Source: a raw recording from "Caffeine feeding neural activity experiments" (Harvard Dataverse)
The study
Five starved, tethered adult female Drosophila were imaged in 4-min trials before, during and after drinking sucrose alone (one fly), or sucrose with 8 mg/ml (one) or 40 mg/ml caffeine (three). Controls are the pre-feeding trials and the sucrose-only fly; trials of one fly are repeated measures.

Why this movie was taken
It is one whole post-feeding trial of high-caffeine fly 3, on an air-supported ball, starting 37.9 min after the start of the trial in which it drank 40 mg/ml caffeine + 8 mg/ml sucrose. Two-photon cross-section of the cervical connective, dorsal up (inferred); axons appear as ellipses, with the paired giant fibres at the dorsal midline. Left: pan-neuronal GCaMP6f (green, calcium) and tdTomato (magenta, anatomy), not motion-corrected. Right: motion-corrected GCaMP dF/F, black 0 or less, blue 40%, red 100%, orange 200%, yellow 300%, white 400% or more; F0 comes from this trial's dim frames. Residual motion can mimic signal, mainly at edges. 243 frames, 0.986 s each (16 scans averaged), 0-239.5 s, so faster events are blurred; about 0.48 µm/px across. No behaviour video was deposited.

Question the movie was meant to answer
What does calcium activity in these axons look like, over time and across the connective, in this trial after high-caffeine feeding?

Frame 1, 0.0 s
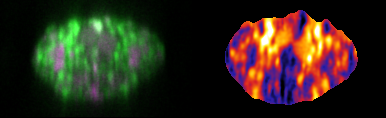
The cervical connective carries nearly all neural traffic between the fly's brain and ventral nerve cord, and this plane cuts across its axons. Descending axons carry commands for walking, grooming, flight and escape, while ascending axons report behavioural state and sensation back to the brain. The paired giant fibres are large descending axons that trigger escape. Spikes let calcium into axons, and GCaMP6f reports the slower sum of those bursts. Caffeine's known targets in animals include adenosine receptors, phosphodiesterases and, at high doses, ryanodine receptors on calcium stores. In flies its wake-promoting effect does not need the one known adenosine receptor and does need dopamine (PMC4751479). This trial asks what pattern of activity exists some 38 minutes after the feeding trial began.

The connective is already active, well above the quiet level of this same trial, with nearly half of its cross-section above 100% dF/F. Both giant fibres, large and dim in raw GCaMP, are raised to roughly 200% dF/F, and neighbouring dorsal axons on both sides reach 400% or more. The ventral midline is only weakly raised, and lateral axons are mixed, so activity is selective and roughly bilateral, as would be expected if paired neurons were recruited together. Dim giant fibres can yield large ratios from modest signals. One frame cannot separate ordinary movement-related activity from a drug effect, or spiking from store release.

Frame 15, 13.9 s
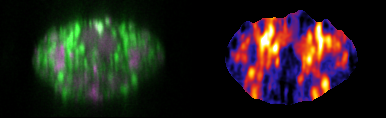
Calcium is draining from much of the connective, most clearly from the giant fibres, while a subset of axons keeps gaining it. Both giant fibres fall together and smoothly, from a little over 200% dF/F to just under 120%, and many lateral and ventral axons sink toward baseline. Over the same 14 s some axons climb: a ventrolateral axon goes from about 250% to over 300%, an axon medial to the dorsal core from about 290% to 370%, and a dorsal axon across the midline from about 340% to 370%. Bleaching or a uniform loss of focus would not lower some axons and raise their neighbours.

The giant-fibre decline takes more than 10 s, much slower than GCaMP6f's own decay after brief firing. It is probably the tail of a calcium rise that began before recording. A large axon has little membrane for its volume, so slow extrusion may prolong the fall; tapering spikes or waning store release could also contribute. Nothing here shows discrete escape commands. The climbing axons cannot merely be clearing an earlier load, so calcium is still entering them, probably through continuing drive. Without behaviour video neither a behavioural link nor a caffeine effect can be established.

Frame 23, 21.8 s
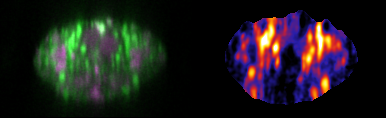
The connective is separating further into axons that are returning to rest and axons that stay active. Calcium in both giant fibres keeps falling without a rebound, from roughly 100% dF/F to about 40–70%, and one fibre remains slightly lower than its partner. Much of the lateral and ventral tissue also sinks, while the flanking dorsal axons stay near or above 400% and the brightest ventrolateral axons barely change.

The giant fibres have roughly halved again in 8 s, which fits slow clearance of an earlier load with little new calcium entry, though weakening spiking or store release would look similar. In the active group, GCaMP6f should have dimmed by now if firing had simply stopped, so these axons probably still receive steady drive, or their calcium is cleared unusually slowly. Neighbouring axons only micrometres apart behave differently, so a uniform drug action on every axon is an insufficient explanation; caffeine could still act through particular upstream circuits.

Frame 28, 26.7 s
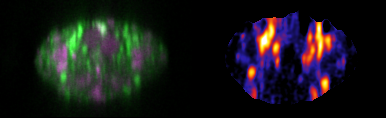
Calcium keeps draining, and the decline has now reached part of the group that had looked persistently active. On one side, the axons just ventral and medial to the brightest dorsal axon slip from about 300–400% dF/F to roughly 200%. Their counterparts across the midline dim more mildly. Lateral axons on both sides fall from about 100–200% to near or below 100%, and the giant fibres drop to a few tens of percent.

The fall is gradual, with no fresh rise, which suggests that drive is tapering or that accumulated calcium is being cleared slowly. My earlier inference of steady drive therefore no longer fits every flanking axon. It still suits the dorsal core, near 400%, and the ventrolateral axons, whose centres stay around 300%. These probably belong to neurons with sustained input, and their presence on both sides hints at a shared behavioural or arousal state. Slower clearance in particular axons, or a caffeine effect, remains possible.

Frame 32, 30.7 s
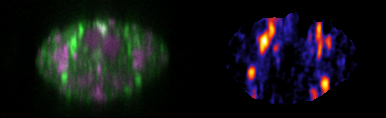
The flanking dorsal axons are now quieting together on both sides, leaving only a small active set. In the medial cluster on one side, calcium falls steadily over 4 s from about 200% dF/F to roughly 50–80%. The matching medial axon across the midline drops from about 300% to near 130%. The parallel timing suggests that paired neurons are losing a shared drive, perhaps as a behaviour or arousal state ends. Halving takes roughly 2–4 s, slower than GCaMP6f's decay after brief firing, so spiking probably tapers or accumulated calcium clears slowly.

The bright dorsal axons beside that cluster also sink, from nearly 400% to about 250%, so my earlier reading of steady drive throughout the dorsal core no longer holds on that side. The opposite core stays near 400% at its centre, and the ventrolateral axons remain around 300%, probably still driven. The giant fibres are at or near this trial's quiet level, so their long decline is almost complete.

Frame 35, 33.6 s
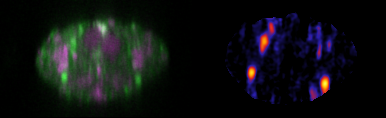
The dorsal axons on both sides are now shutting down, leaving a ventrolateral pair as the main holdouts. In the core that had held near 400% dF/F, calcium halves to about 200% within 3 s, and the axon just dorsal to it also falls, from about 270% to just over 100%. Across the midline, the dorsal axons drop faster, from about 250% to below 100%. The decline is smooth, with no new burst. Shared drive is probably ending on both sides, with the difference reflecting unequal starting loads, firing or clearance.

My suggestion that the remaining dorsal core was still steadily driven must be withdrawn; its drive has probably weakened too. The connective itself has also come to rest: its tdTomato landmarks slid together by about 2 µm sideways from roughly 14 s onward and stopped by about 31 s, just as most of the calcium drained. A held neck or body posture may therefore have accompanied the opening activity and relaxed with it. The ventrolateral axons stay near 300% at their centres on both sides, so focus loss does not readily explain the dorsal decline. They probably still receive separate, tonic input, although unusually slow clearance remains possible. Caffeine's role cannot be judged from this decline alone.

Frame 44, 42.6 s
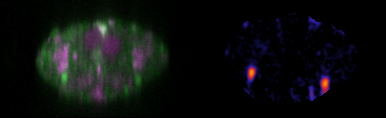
The dorsal axons finish shutting down, leaving a ventrolateral pair as the only axons in this plane with strong, lasting calcium. In the last dorsal core, calcium halves from about 200% dF/F to near 100% within 2 s, falls to roughly 50% by 37 s, then fades into the background by 42.6 s. The dorsal axons across the midline fade over the same period, and the giant fibres stay at their quiet level. This smooth, slowing decay without rebound suggests that firing has largely stopped and residual calcium is being cleared. A separate group, at the dorsal margin on both sides, rises to roughly 70–110% at 38.6 s and is mostly gone a second later, probably a short volley in other axons.

The ventrolateral axons now decline too, by about a third, so I would soften my claim that they receive steady tonic input. Had they simply stopped firing and cleared calcium like the dorsal core, they would be nearly dark. They probably retain weakening drive, shared across the midline, although slower clearance or store release could also contribute. Such wide quiet argues against a continuous, connective-wide calcium rise after caffeine, but not against subtler effects.

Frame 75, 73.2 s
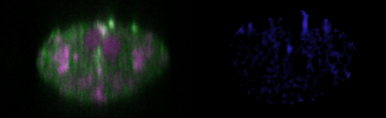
The connective settles into its quietest state so far, broken by a one-second burst in dorsal-margin axons. The ventrolateral pair loses its remaining calcium, to roughly 50–100% dF/F by 47.5 s and nearly to baseline by 52.5 s, so any shared drive to it has probably ended. At 47.5 s, axons along the dorsal margin on both sides jump to about 100–200%, and within a second they are back near 30%. Raw GCaMP there rises up to nearly threefold while tdTomato changes by less than a fifth and the connective stays in place, so displacement is a poor explanation. Such brief bilateral recruitment probably reflects a short shared input, quite unlike the earlier long decline, and it repeats the smaller rise at 38.6 s.

One ventral axon stays modestly raised, near 40%, through 68.3 s, then fades, without an obvious partner. By 72–73 s, weak new signals, mostly below 70%, appear dorsally and in a midline axon below the giant fibres. The tissue has not moved at that moment, so these probably mark new activity. Baseline here means this trial's low level, not proven silence, and caffeine has not prevented these axons from reaching it.

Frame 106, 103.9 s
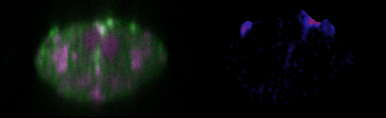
The connective remains largely at rest for another 30 s, but axons along the dorsal margin fire a run of short bilateral bursts. At 74.2, 84.1, 95.0 and 103.9 s, margin axons on both sides rise together, to about 120–140% dF/F in the first burst and 60–85% in the others, and each burst is falling or gone a second later. The spacing is 9–11 s, which suggests a recurring command or sensory volley shared across the midline. Between bursts, dorsal midline axons above the giant fibres reach about 40–50% at 77–83 s and again at 99.0 s. The giant fibres stay quiet, giving no sign of a sustained escape-pathway response.

Raw GCaMP at the margin rises by a fifth to more than double in these bursts, with less change in tdTomato, so firing is probable, perhaps around small movements. The tissue does shift by a few tenths of a micrometre at 95.0 and 103.9 s, so part of those two rises may be displacement, but it hardly moves at 74.2 s, where the burst is largest. The midline axon raised at 73.2 s is dark by 78.2 s and only faintly raised again at 103.9 s, so it did not begin a lasting rise.

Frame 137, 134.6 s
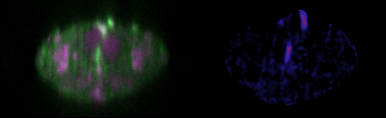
Two separate axons fire intermittently while most of the connective stays at rest. The dorsal-edge signals fade within a second, and the midline axon below the giant fibres rises briefly to about 30–40% dF/F near 106 s. At 122.7 s one dorsal axon reaches about 70–100% with the midline axon faintly raised beside it; two seconds later that axon has dropped and its dorsal midline neighbours are up instead, near 60%. By 134.6 s the same dorsal axon is back near 80% and the midline axon peaks near 80% with it.

At 127.7 s axons along the dorsal margin on both sides burst together to about 120–150% and are back near 10% a second later. The tissue stays in place and raw GCaMP there rises far more than tdTomato, so this is probably another short shared volley, like those in the previous half-minute.

The midline axon lies inside the tissue and brightens in raw GCaMP, so calcium entry from renewed firing is likely. It was also raised at 73.2 s, so it probably receives intermittent input. Its coincidence with the dorsal axon hints at shared drive but does not show it. The giant fibres stay quiet. Such selectivity does not suggest generalized calcium release by caffeine, though altered upstream excitability remains possible.

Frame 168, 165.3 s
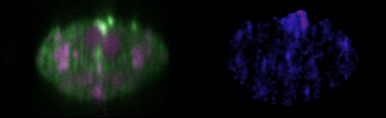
The midline axon below the giant fibres and the dorsal axon now often rise and fall at different times, so the shared drive I suggested at 134.6 s looks less likely. The dorsal axon is near 80% dF/F at 139.5 s while the midline axon has faded to about 25%. The midline axon then peaks twice, near 145–147 s and 154–157 s, and at the end of each peak the dorsal axon is weak. By 160.3 s the dorsal axon has risen again, drops almost to baseline at 162.3 s and returns near 80% by 165.3 s. Each probably receives its own intermittent input, with calcium clearing between bursts.

Dorsal-margin axons on both sides burst again at 159.3 s, to about 95–125%, and fall below 50% a second later, with no matching jump of the tissue. From about 143 to 154 s the whole connective also drifts roughly 1 µm dorsally, and faint signal becomes more scattered across it by 165.3 s. The images are blurrier at that moment, so movement may explain part of the scatter, perhaps with a weak, broad calcium rise. The giant fibres remain near their quiet level, and nothing yet resembles the strong activity at the start.

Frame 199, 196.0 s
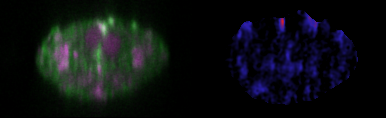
A different dorsal axon gains calcium slowly while the rest of the connective stays low but no longer falls fully back to baseline. This small axon, above one giant fibre at the dorsal edge, climbs gradually through the whole interval, from about 40% dF/F at 165 s to 55% at 178 s, 70% at 186 s and near 100% at 195 s. Its raw GCaMP rises by over a third while tdTomato in the same place is unchanged, so displacement does not explain the climb. A rise lasting half a minute points to slowly growing drive or slowly accumulating calcium, not a burst.

The dorsal axon followed since 122.7 s keeps firing intermittently: it peaks near 90% at 170.2 s, sags, returns to about 80% at 180.1 s and to nearly 70% at 195 s, then dips at 196.0 s. The midline axon peaks with it at 170.2 s but is weak at 180.1 s and peaks alone near 188–190 s, so their inputs may sometimes coincide without being tightly coupled.

The average signal inside the connective roughly doubles, from about 6% to 11%, with central and ventrolateral axons leading. The dorsal drift had already stopped, so this is probably a weak, broad calcium rise. The giant fibres stay quiet, so there is still no return to the opening state.

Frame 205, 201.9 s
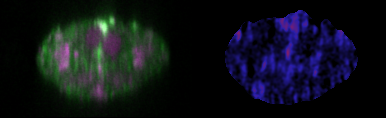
The connective is gaining calcium broadly, with a few axons ahead of the rest. The small dorsal axon above one giant fibre stays near 85–110% dF/F through 200.9 s and drops to about 60% a second later. One frame cannot show whether this is a real pause: its raw GCaMP dims only slightly, and the tissue does not move. Having built up over half a minute, its signal is still best explained by sustained drive.

At 201.9 s the dorsal midline axons between the giant fibres rise to about 60–70%. Their raw GCaMP also brightens, so new firing is probable, but one frame cannot show whether it will last. A dorsal axon on the far side of them peaks near 80–90% at 197.9 s and flickers after that, suggesting brief bursts.

The midline axon below the giant fibres climbs again to 60–70%, probably from renewed intermittent input. Around it, ventral-medial and ventrolateral axons reach about 50%, and the average inside the connective climbs from about 11% to 15% in 6 s. tdTomato is almost steady, so this is mostly calcium, perhaps a change in the fly's state. The giant fibres stay near rest.

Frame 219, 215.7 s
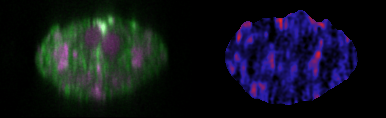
Activity is returning across scattered axons, and a strong burst along the dorsal margin is added to it, while the giant fibres stay near rest. The small dorsal axon above one giant fibre recovers within a second of its dip, climbs to about 100% dF/F by 206.8 s and nearly 200% by 210.8 s, then eases to about 100% at 215.7 s. This graded rise and fall, followed by raw GCaMP with tdTomato steady, is most simply renewed firing.

At 211.8 s axons along the dorsal margin on both sides jump together to about 120–150%, halve within a second and largely fade by 213.8 s, another short bilateral volley. A weaker rise follows at 214.7–215.7 s; the tissue jumps by about 0.4 µm at 214.7 s, so its start is less trustworthy.

The dorsal midline group fades by 206 s and rises again near 213 s. A dorsal axon across the midline reaches about 90% by 211.8 s, then fades. Deeper, a ventral-medial axon peaks near 100% at 210.8 s as ventrolateral axons on one side also rise; lateral axons on the other side follow at 213.8–215.7 s. The average inside the connective reaches about 20%, so these separate inputs ride on a broader rise, perhaps a change in behavioural state.

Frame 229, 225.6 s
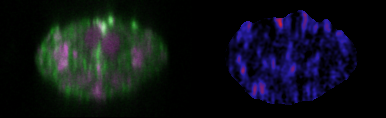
Axons along the dorsal margin on both sides fire another brief burst, while the giant fibres stay quiet. Within about 1 s, at 218.7 s, calcium there jumps to roughly 150–200% dF/F. Half or more is lost by 219.7 s, apart from one dorsolateral edge axon that peaks then near 150%, and the margin is back at 20–40% by 220.7 s. A weaker flicker follows at 222.7 s. The time course fits a short volley followed by calcium clearance, unlike the drawn-out opening decline. Raw GCaMP brightens at the margin far more than tdTomato does, and the tissue hardly moves. This is the strongest of a series of similar bursts seen since 38.6 s, and the two sides rise together each time, so a recurring shared input is the simplest reading. What the fly does at these moments is unknown.

The interior lateral axons fade from about 85% to 45% by 217.7 s, so their rise was transient. The small dorsal axon above one giant fibre stays at about 70–110%, while a ventrolateral group on one side holds near 50–70%. These axons probably have separate, weaker drive on top of a broad rise that now averages nearly 20%. The burst does not restore the opening state.

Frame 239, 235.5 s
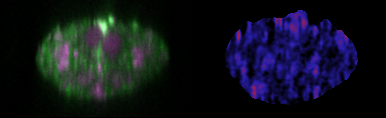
The connective holds a low, broad level of calcium as the trial nears its end, with the dorsal midline axons beside and between the giant fibres rising once more. These axons are mostly below 50% dF/F at 233.6 s and reach about 60–90% by 235.5 s. Their raw GCaMP brightens too, so renewed firing is probable. The average inside the connective has stopped climbing and stays near 18–20%, which suggests a weakly raised state being maintained, well below the opening level.

The small dorsal axon above one giant fibre drifts down from about 85% to 60–75%, apart from one jump at 233.6 s to roughly double that. The tissue shifts by about 0.4 µm in that same second, so the jump may be displacement. Its slower decline is matched by raw GCaMP and probably reflects weakening drive.

Ventrolateral axons on one side remain near 60–100%, probably under weak drive. The giant fibres stay quiet. The opening state has not returned, so caffeine is not holding these axons continuously at that level, though subtler effects cannot be judged from this trial alone.

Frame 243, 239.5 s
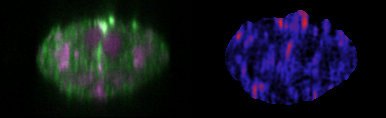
The midline axon below the giant fibres receives another burst of input as the trial ends. Its calcium is near 30% dF/F at 237.5 s, slightly higher a second later and about 80% at 239.5 s. Raw GCaMP brightens along the same interior axon, so renewed firing is more likely than displacement, in keeping with its repeated earlier rises.

A dorsal axon across the midline from the small edge axon builds from about 60% at 236.5 s to around 100%, probably through its own firing; the edge axon is similarly high. The midline group between the giant fibres drops for a single frame at 238.5 s and returns to about 50–60%, so its rise at 235.5 s has not clearly ended. Dorsal-margin axons flicker weakly on both sides at 236.5–237.5 s.

The giant fibres remain quiet. After the opening state drained away, this trial shows about two minutes of near rest with short bilateral margin bursts and axon-specific firing, then a slow, weak, broad rise that is still present at the end. Whether caffeine altered that pattern requires comparison with pre-feeding and sucrose-only trials.

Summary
The cervical connective carries descending commands and ascending feedback between brain and ventral nerve cord; GCaMP6f reports calcium in its axons, shaped by both spiking and clearance. At 0 s nearly half of the cross-section is above 100% dF/F on both sides: the giant fibres are near 200%, flanking dorsal axons reach 400% or more, and the ventral midline is only weakly raised. Calcium then drains in stages. The giant fibres and many lateral axons decline first, while some medial, dorsal and ventrolateral axons still climb until about 14 s. The giant fibres near rest by about 30 s, dorsal axons fall mainly at 27–40 s, and a ventrolateral pair lasts until about 52 s. Meanwhile the connective slides about 2 µm sideways, settling by 31 s, so posture probably changed too. The likely cause is waning drive combined with clearance at different rates. Afterwards most axons rest, with one-to-two-second bursts along the dorsal margin on both sides (clearest at 47.5, 74.2, 127.7, 159.3, 211.8 and 218.7 s) and repeated rises in one midline axon. From about 150 s a weak, broad rise builds, led by one small dorsal axon, and averages about 20% after 210 s. The giant fibres stay quiet, and the opening state does not return.

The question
The movie answers the descriptive question partly. It shows strong, widespread but selective calcium that drains over about 50 s (compare 0.0 and 30.7 s), then near rest with brief local activity (103.9 s), then a slow, low rise (201.9 and 239.5 s). It misses how the opening state began and averages away fast events. "Rest" is relative, since F0 comes from this trial, and about 1 µm of dorsal drift at 143–154 s may add slightly to the late rise.

It cannot show whether caffeine caused any of this. In this same fly's unfed trial, in which it walked and moved its forelegs and proboscis, never more than 3% of the cross-section exceeded 100% and the giant fibres stayed below 30%, so the opening state is not what those movements produced then. Neither of two trials from other high-caffeine flies, 5 and 32 min after feeding began, showed it either, so it is not constant after feeding. Those ratios each have their own F0, and constant walking raises it. This fly's other trials and the sucrose-only fly are still needed.

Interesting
1. Axon groups switch off in a staggered, roughly bilateral order (0–52 s), some rising while the giant fibres fall. Paired neurons may share drive that ends at different times, or a slow wave may be passing. The order is clear, its cause uncertain. In other flies, walking-related descending axons lie across the dorsal connective and prominent grooming-related pairs lie ventrally (PMC9605690), so the order could follow behaviour. Longer recordings with behaviour video would show whether it recurs and tracks movement.

2. Giant-fibre calcium takes about 15 s to halve at first and 8–10 s to halve again, whereas late dorsal axons halve in 2–3 s. Large calibre, tapering firing or store release could explain this. I am confident of the slow fall, not its mechanism. Electrophysiology with calcium imaging could identify spiking; ryanodine-receptor knockdown in giant fibres could test stores.

3. Dorsal-margin axons on the two sides burst together about ten times, at 9–11 s intervals between 74 and 104 s. GCaMP there rises much more than tdTomato, so I am fairly confident this is firing. It could accompany a small repeated movement; behaviour video would test that.

4. An interior midline axon repeatedly rises without the giant fibres (73, 134.6, 145, 155, 170, 189, 202 and 239.5 s), so it may carry an intermittent behavioural or internal-state signal. I am moderately confident it is firing. Sparse driver lines could identify it.

